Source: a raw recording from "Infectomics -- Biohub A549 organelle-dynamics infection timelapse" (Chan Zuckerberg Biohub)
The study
Live A549 human lung adenocarcinoma cells carrying fluorescent reporters are imaged over time on Mantis, a combined label-free and light-sheet fluorescence microscope. Three conditions were filmed, 81 fields each: uninfected (well B2), dengue virus at MOI 5 (B3) and Zika virus at MOI 5 (B4).

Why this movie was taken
It is one of many fields in a survey collection and was not chosen for what it shows, so it may be uneventful. This field is from the dengue well, B3. Left panel: fluorescence, green = CAAX-mScarlet (plasma membrane), magenta = H2B-IFP (nucleus). Right panel: label-free phase of the same field, one plane. No channel reports which cells are infected. 11 frames, 120 min apart, from 5 h to 25 h after infection (taking the archive's 'hours post perturbation' as the first frame); 0.260 µm per pixel. Fluorescence is a projection that may not span the cells' whole depth, shown with gamma 0.7 and fixed contrast; the brightest parts can saturate. Bleaching, drift and focus were not corrected. Fields of one well can overlap, so they are not independent replicates.

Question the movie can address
What, if anything, changes in the cells' membranes, nuclei, shape, number or phase texture over these hours in the dengue-exposed well?

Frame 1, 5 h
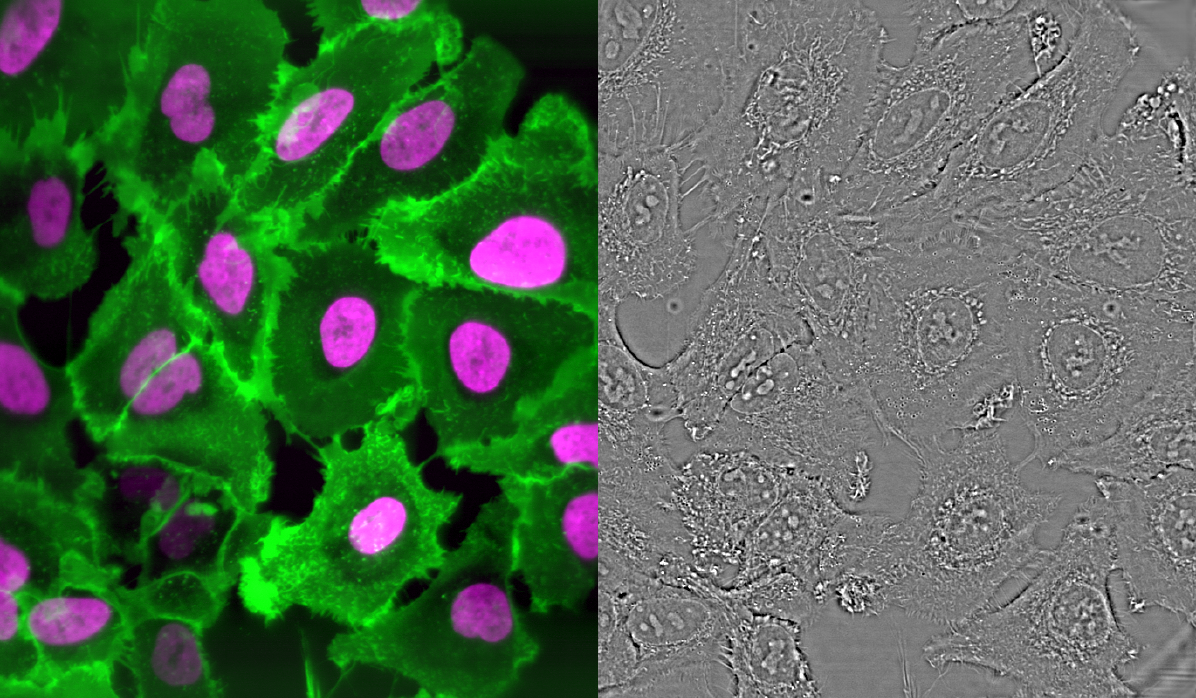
These A549 cells form a flat, nearly confluent epithelial sheet. CAAX-mScarlet, tethered by its lipid anchor to the inner plasma membrane, outlines their margins, and H2B-IFP sits in chromatin and reports nuclear shape and division. Dengue virus is known to enter by endocytosis, then translate and copy its RNA on remodelled ER around the nucleus, with new virions usually leaving within about a day. The movie therefore spans roughly the first replication cycle, and asks whether that hidden work alters cell shape, adhesion, nuclei or survival.

At 5 h the cells look healthy and well attached. They are broadly spread, with short spikes and ruffles along their edges, and membrane signal is strongest where neighbours meet or overlap, leaving a few bare gaps. The nuclei are smooth interphase ovals, one much larger and perhaps polyploid; H2B-poor patches probably correspond to the dense nucleoli seen in phase. No cell is clearly in mitosis. Granules, probably lipid droplets, mitochondria and vesicles, ring many nuclei, as is common in uninfected A549 cells. Reporter brightness differs from cell to cell, most likely through unequal expression, so it cannot identify infected cells. Nothing here can yet be assigned to dengue; this is the baseline.

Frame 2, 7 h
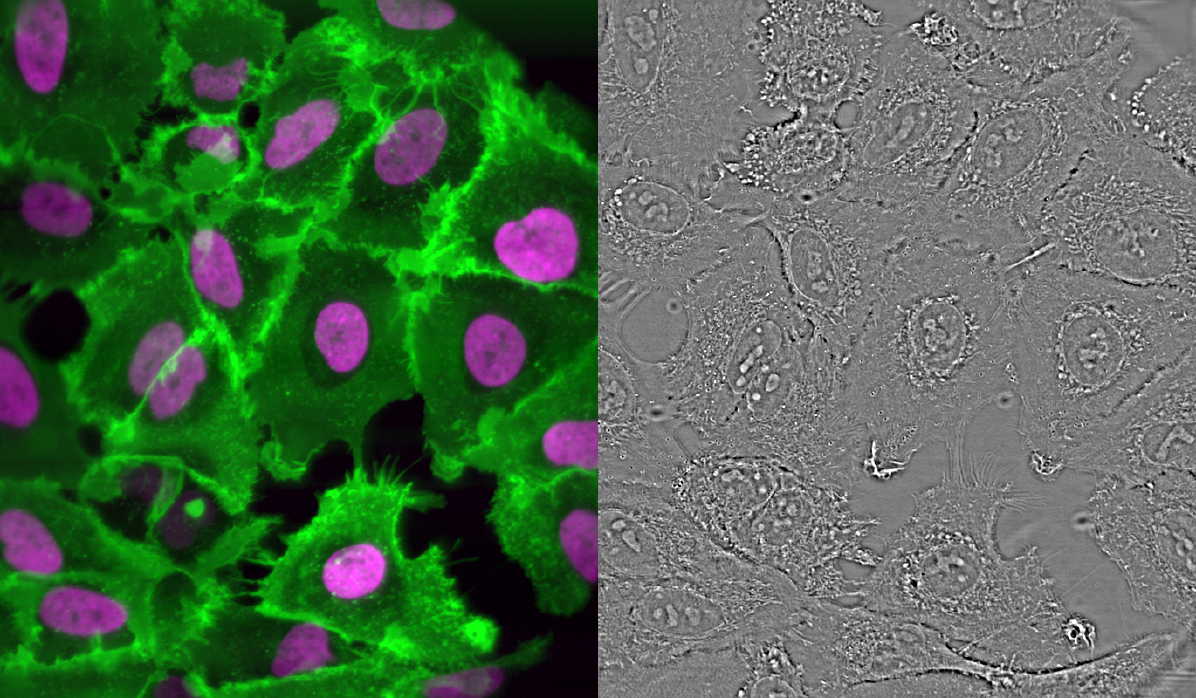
The sheet is still behaving like motile, dividing epithelium. The strongly labelled cell beside the gap has pulled away from its upper neighbours, and its nucleus has moved with the body. Thin membrane strands still point back toward them; these are probably retraction fibres, held by old adhesions as actomyosin draws the rear in. Its bright ruffled edge has switched to the opposite lower side, which suggests repolarised, Rac-driven protrusion. The bare gap widens because this contact loosened, with no sign of cell death.

In the upper part of the sheet, one cell with an indented nucleus has been replaced by two compact, granular neighbours with smaller nuclei. They are probably daughters of a division completed between frames, still respreading, though mitosis itself was not caught. The large nucleus nearby has become notched, perhaps through mechanical squeezing.

Migration and division are both ordinary in A549 cells, so neither shows a dengue effect; viral replication may be under way unseen.

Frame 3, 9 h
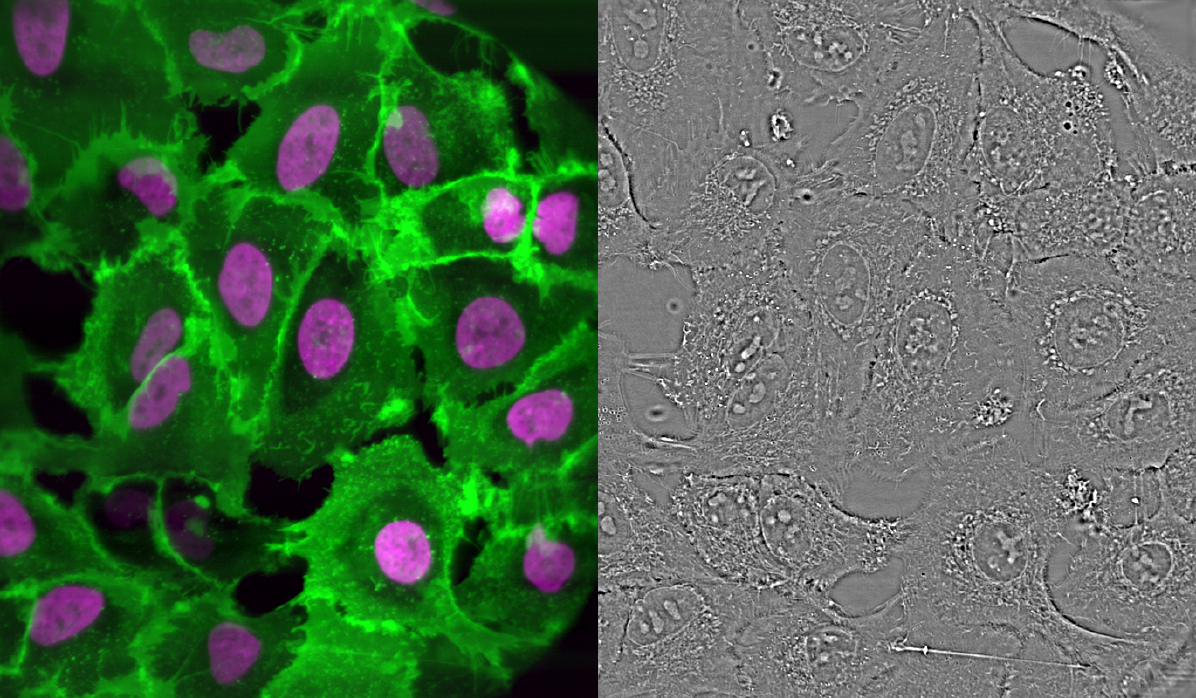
The sheet is closing its gap and adding cells. The strongly labelled cell that had backed away from its upper neighbours has spread again: the strands spanning the gap are gone, and its broad margin now nearly meets theirs, leaving only smaller holes. Its retreat at 7 h was therefore a passing phase of crawling, not lasting loss of adhesion.

The cell with the large, notched nucleus has apparently divided. Two smaller, H2B-rich nuclei of nearly equal content now lie side by side with a CAAX-rich border between them, so mitosis and cytokinesis probably fell between frames. Its earlier size more likely reflected duplicated DNA in G2 than polyploidy, as I suggested at 5 h. The two compact cells I took for daughters at 7 h have flattened and moved apart, fitting post-mitotic respreading.

Other nuclei stay smooth or only mildly deformed, except for two neighbours beside the strongly labelled cell. Their tips are drawn out toward each other along a faint H2B thread, probably a stretched chromatin bridge left by an earlier division. Any dengue replication has not visibly stopped division or spreading here.

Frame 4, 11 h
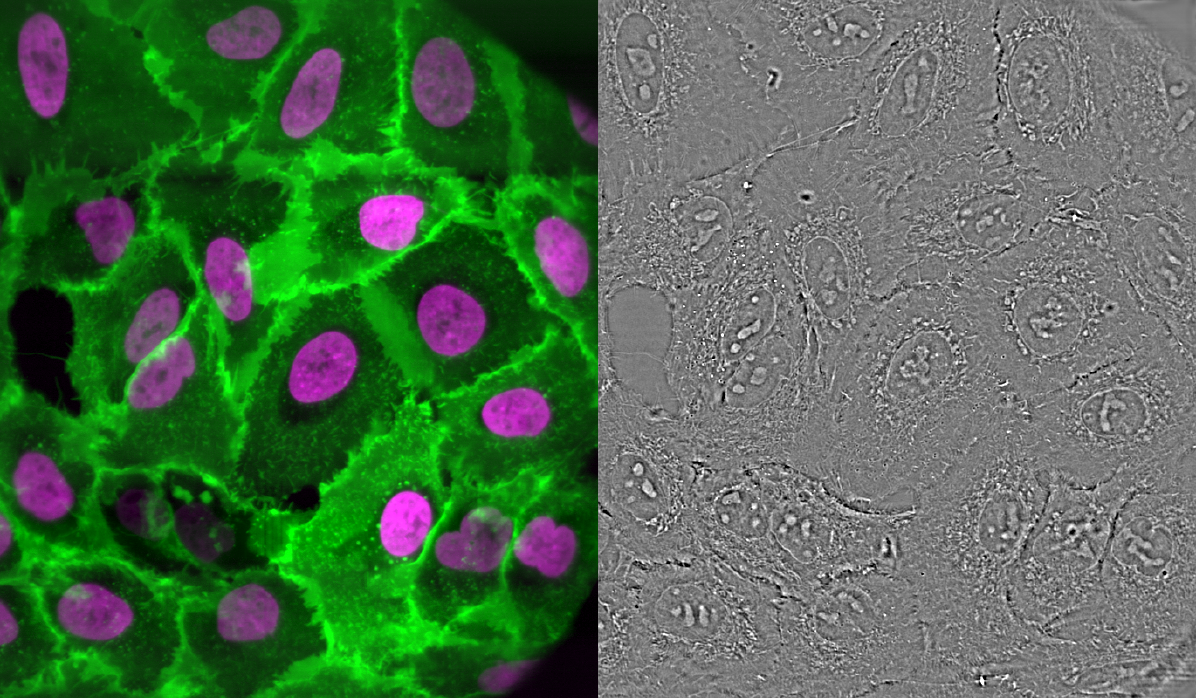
The daughters of the division inferred at 9 h have crawled apart without fully separating their chromosomes. Their nuclei, now larger and flatter in early G1, lie about 45 µm apart, yet a fine, continuous H2B thread still joins them. This is probably a chromatin bridge, left when sister chromatids stayed entangled or fused through anaphase. It confirms that the two are sisters and shows that their mitosis was imperfect.

The sheet is meanwhile sealing itself by spreading and overlap. The two central cells, separated by a cleft at 9 h, now meet along a broad CAAX-rich band, probably where thin lamellae slide over one another and double the membrane signal. Most bare gaps have closed or shrunk, so adhesion and actin-driven protrusion still work.

Beside the strongly labelled cell, two nuclei, one of them lobed, now lie where one was clear. Together they hold about twice the H2B of that one nucleus, so a cell crawling in is likelier than a division; the lobes may reflect squeezing.

Phase texture around the nuclei remains granular, without obvious large vacuoles, blebbing or dying cells. Any dengue replication still leaves no recognisable mark on this sheet.

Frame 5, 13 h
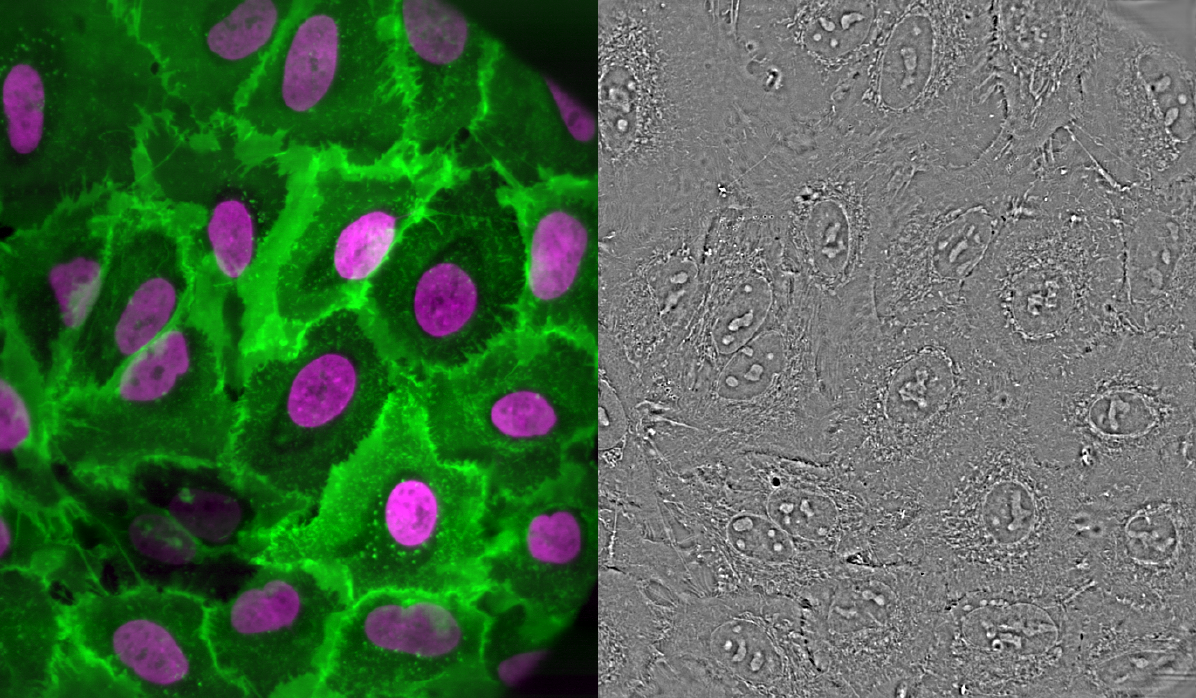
The sheet is rearranging by crawling, and its cells keep trading places while staying attached. The cell below the large bare gap has apparently moved up and outward into it, since its nucleus now sits at the field's edge where the gap has closed. Fine membrane strands and small new openings lie in its wake, probably retraction fibres left on old adhesions. The weakly labelled pair has swivelled, one nucleus rising as the other sank, with CAAX-bright clusters still near the nuclei, perhaps endosomal or Golgi membrane.

This motility is also pulling on the chromatin bridge. The H2B thread between the sister nuclei from the 9 h division has stretched with them, to about 50 µm between nuclear centres; it is brightest where it leaves each nucleus and very thin midway, as expected of chromatin drawn out under tension.

The cell with the lobed nucleus has probably slid beneath the strongly labelled cell along the sheet, its nucleus now elongated. The remaining neighbour's notched nucleus has become rounder, which supports reversible squeezing over lasting nuclear damage.

No mitosis or death is evident, and perinuclear texture stays granular. Vigorous motility is normal for A549, so no dengue effect can be identified.

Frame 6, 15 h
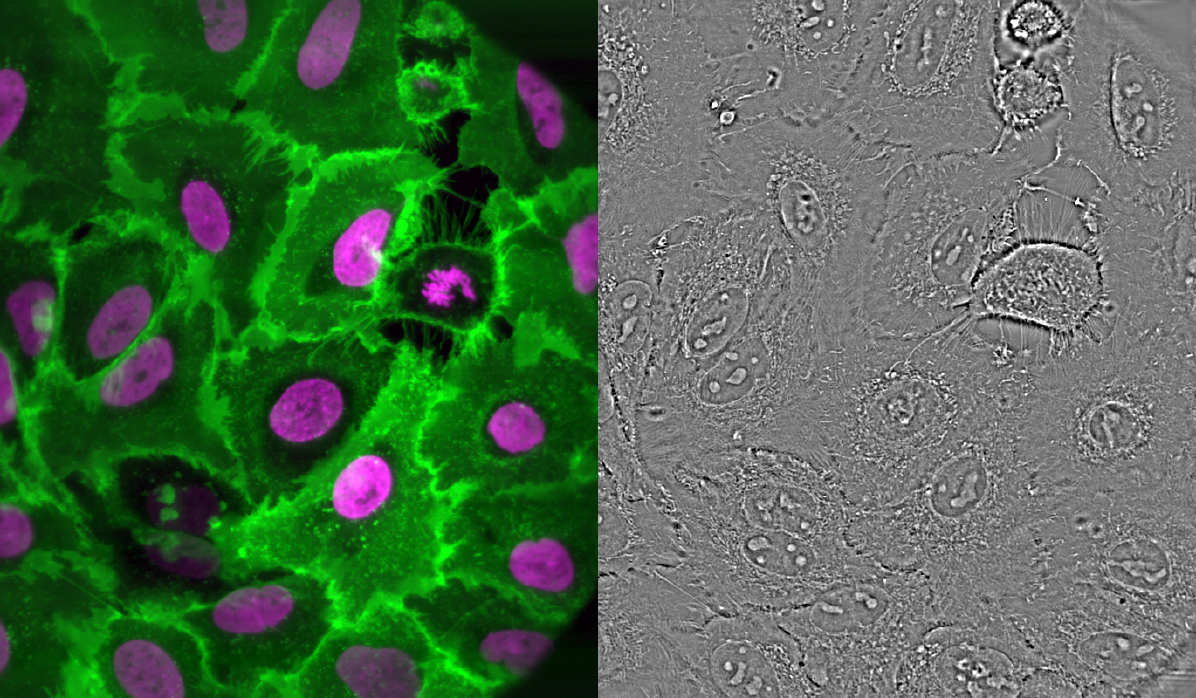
The sheet is caught in the act of dividing, the first direct view of mitosis here. The cell beside the brightly labelled central neighbour had a round, intact nucleus with nucleoli at 13 h; its H2B is now a ragged horseshoe of condensed chromosomes and its nucleoli have vanished from phase, which fits prometaphase. Its nuclear envelope has probably broken down, and spindle microtubules are gathering the chromosomes. The body has drawn in and thickened, leaving gaps crossed by parallel retraction fibres. In other cells, such fibres hold the rounding cell in place and help orient its spindle.

The bright central neighbour itself still trails the chromatin bridge toward its sister. The nuclei are now nearly 60 µm apart and the thread is kinked, with a dim stretch in the middle, so it is close to breaking.

At the upper edge, two small, rounded, ruffled bodies joined at a narrow waist lie where one flat cell had been, probably daughters finishing cytokinesis. Their H2B is faint, perhaps because they rise beyond the projected depth, so apoptotic fragmentation remains possible; respreading would exclude it.

Elsewhere, nuclei stay interphase and neighbours stay spread. Some cells can still enter mitosis at 15 h, but whether these are infected is unknown.

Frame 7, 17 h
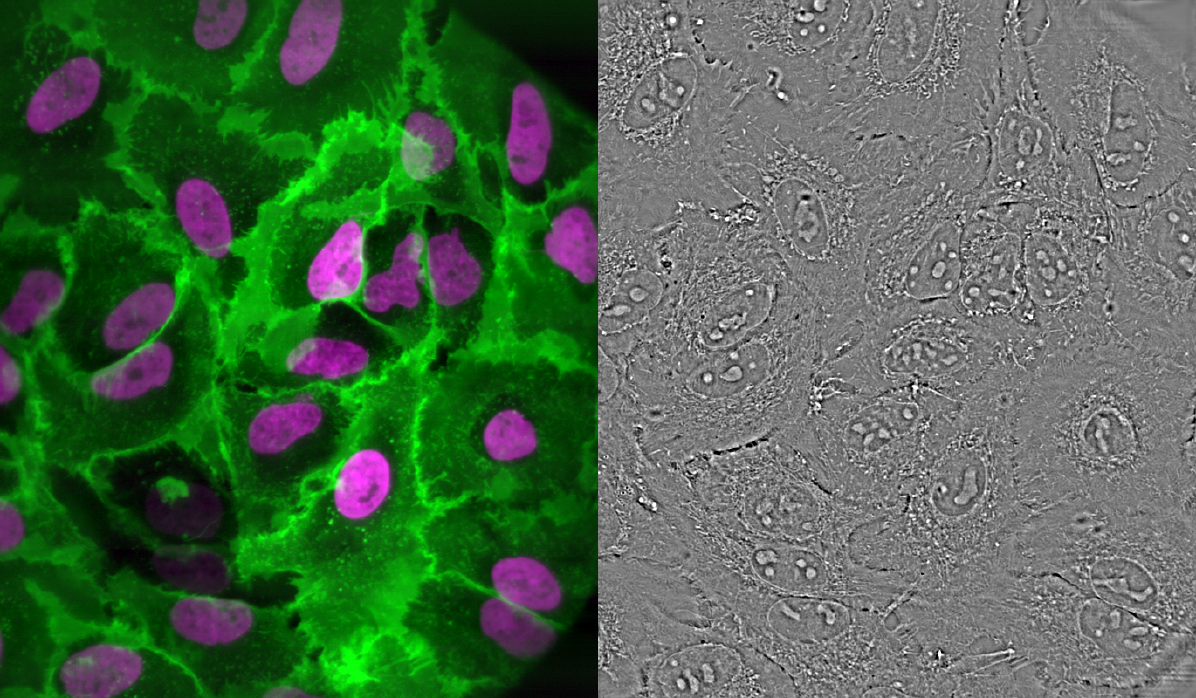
Two divisions have finished here, and both left chromatin behind. The cell caught in prometaphase at 15 h is now two nuclei of similar H2B brightness, separated by a straight CAAX-rich border, with nucleoli visible again in phase. The daughters have respread over the gaps that the retraction fibres crossed. One nucleus is lobed and its sister pointed, and each has a small H2B-positive speck at its margin, which favours a segregation error over simple crowding.

Below them, one large speckled nucleus has been replaced by two smaller nuclei of almost equal H2B content. Every neighbouring nucleus can be followed into this frame, so this was almost certainly another division. A faint H2B body lies between these sisters, against the lower one, probably chromatin left in the cleavage plane.

The chromatin bridge from the 9 h division has lost its middle, leaving a stub on each nucleus. It probably broke 8 to 10 h after mitosis; in other human cells bridges last about 10 h and actomyosin force breaks them [PMC7347108].

Near the upper edge, the ruffled bodies have given way to a spread cell with a smooth nucleus, which supports division over apoptosis. Infection status remains unknown, and no dengue-specific injury is apparent.

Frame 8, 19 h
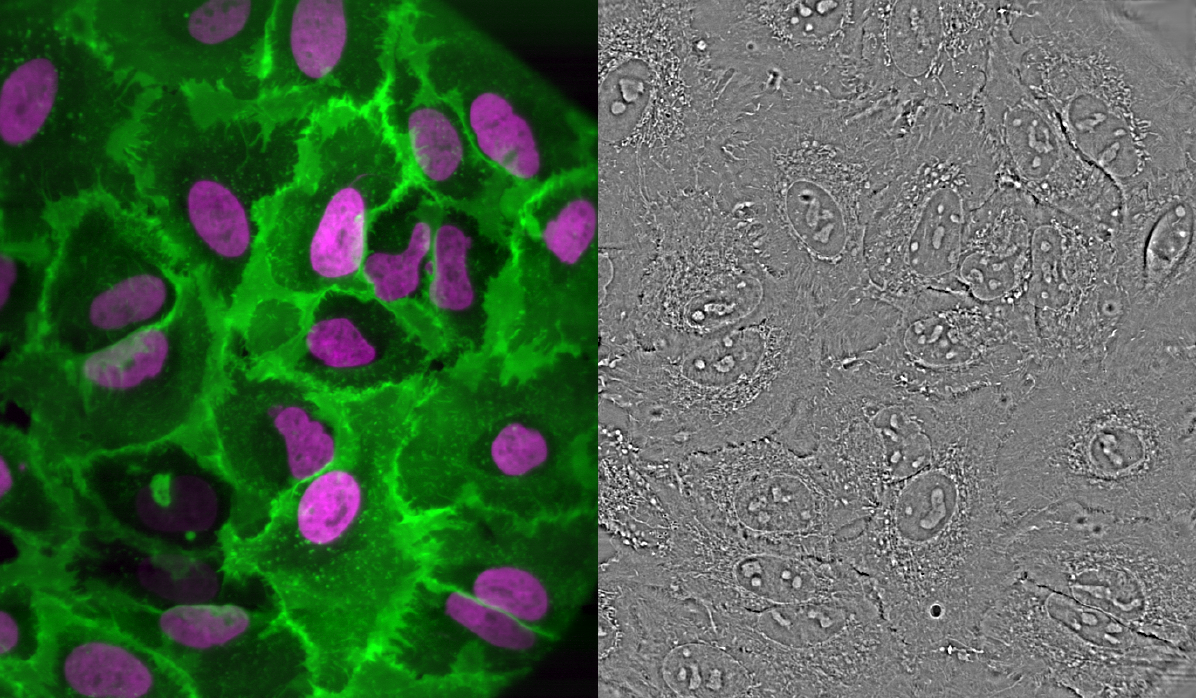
The newest daughters have settled into interphase, but their nuclei have not rounded up. One has a narrower, longer arm and its sister has become a waisted rod with a small side bud. The small H2B-positive body between them at the CAAX-rich border persists from 17 h. It is probably a micronucleus or lagging chromatin left outside the main nucleus, which supports a segregation error, though squeezing by neighbours could add to the shape. Such errors are common in aneuploid cancer lines and need no virus.

The second pair of sisters shows the same fault more openly. A fine H2B thread now runs from the upper nucleus toward the faint body at the tip of the lower one, as their nuclei draw apart. The body is therefore probably chromatin from a bridge between them. The lower nucleus has also become lobed as a brightly labelled neighbour's nucleus moved against it, so compression is the likely cause of that change.

The older broken bridge survives as stubs on both of its nuclei. The sheet stays attached, and perinuclear granules persist without clear vacuolation or death, so no injury can be assigned to dengue.

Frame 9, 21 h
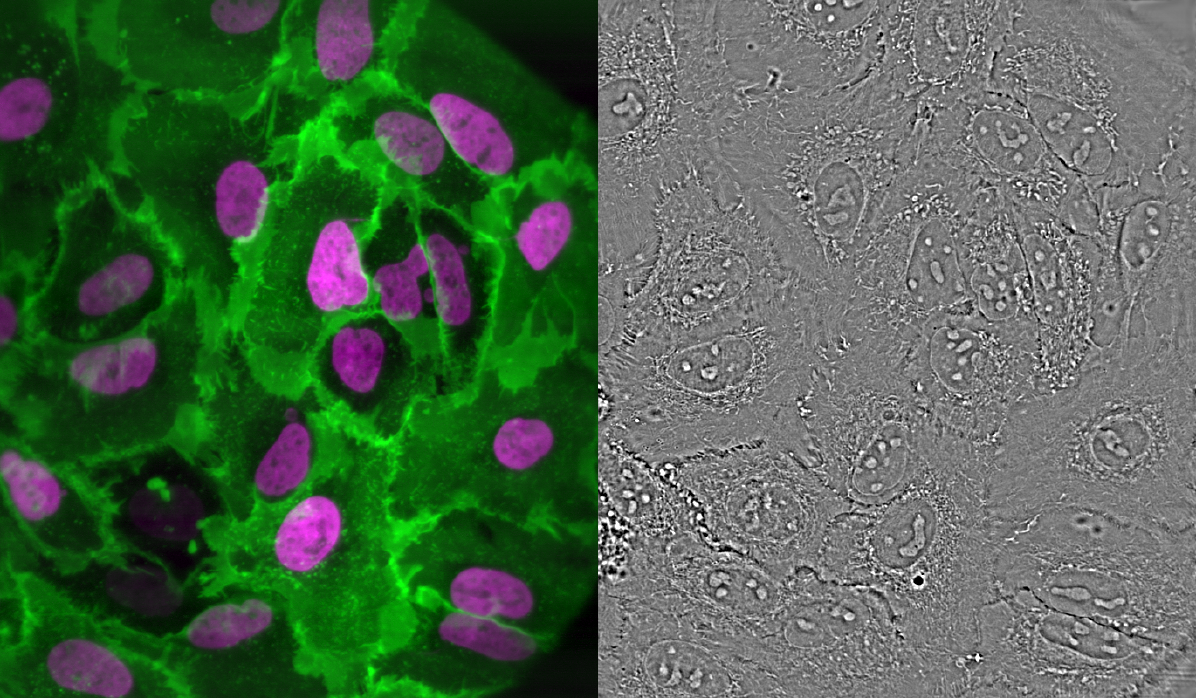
The sheet's nuclei are showing which deformations are elastic and which are not. The lower nucleus lobed against its bright neighbour at 19 h is a smooth oval again now that they have moved apart, which supports squeezing. The faint body at its tip has become a rounder H2B-positive sphere that looks almost detached, and it now carries the thin H2B thread pointing back to the sister nucleus. It is thus probably a micronucleus forming from bridge chromatin, as described in other human cells [PMC2851613].

The 15 h mitosis's daughters differ. The waisted nucleus has straightened into a smooth rod, but its sister keeps its arm. The small body by their border has rounded up on the armed sister's side, and the other's side bud now looks like a separate faint sphere. Small chromatin bodies in both daughters strengthen the case for missegregation.

At the left edge, a cell with a clear nucleus has come into view beside coarse, refractile vesicles in phase. Stress, lipid loading or a thickened cell could explain them; nothing ties them to dengue. Elsewhere the sheet stays attached.

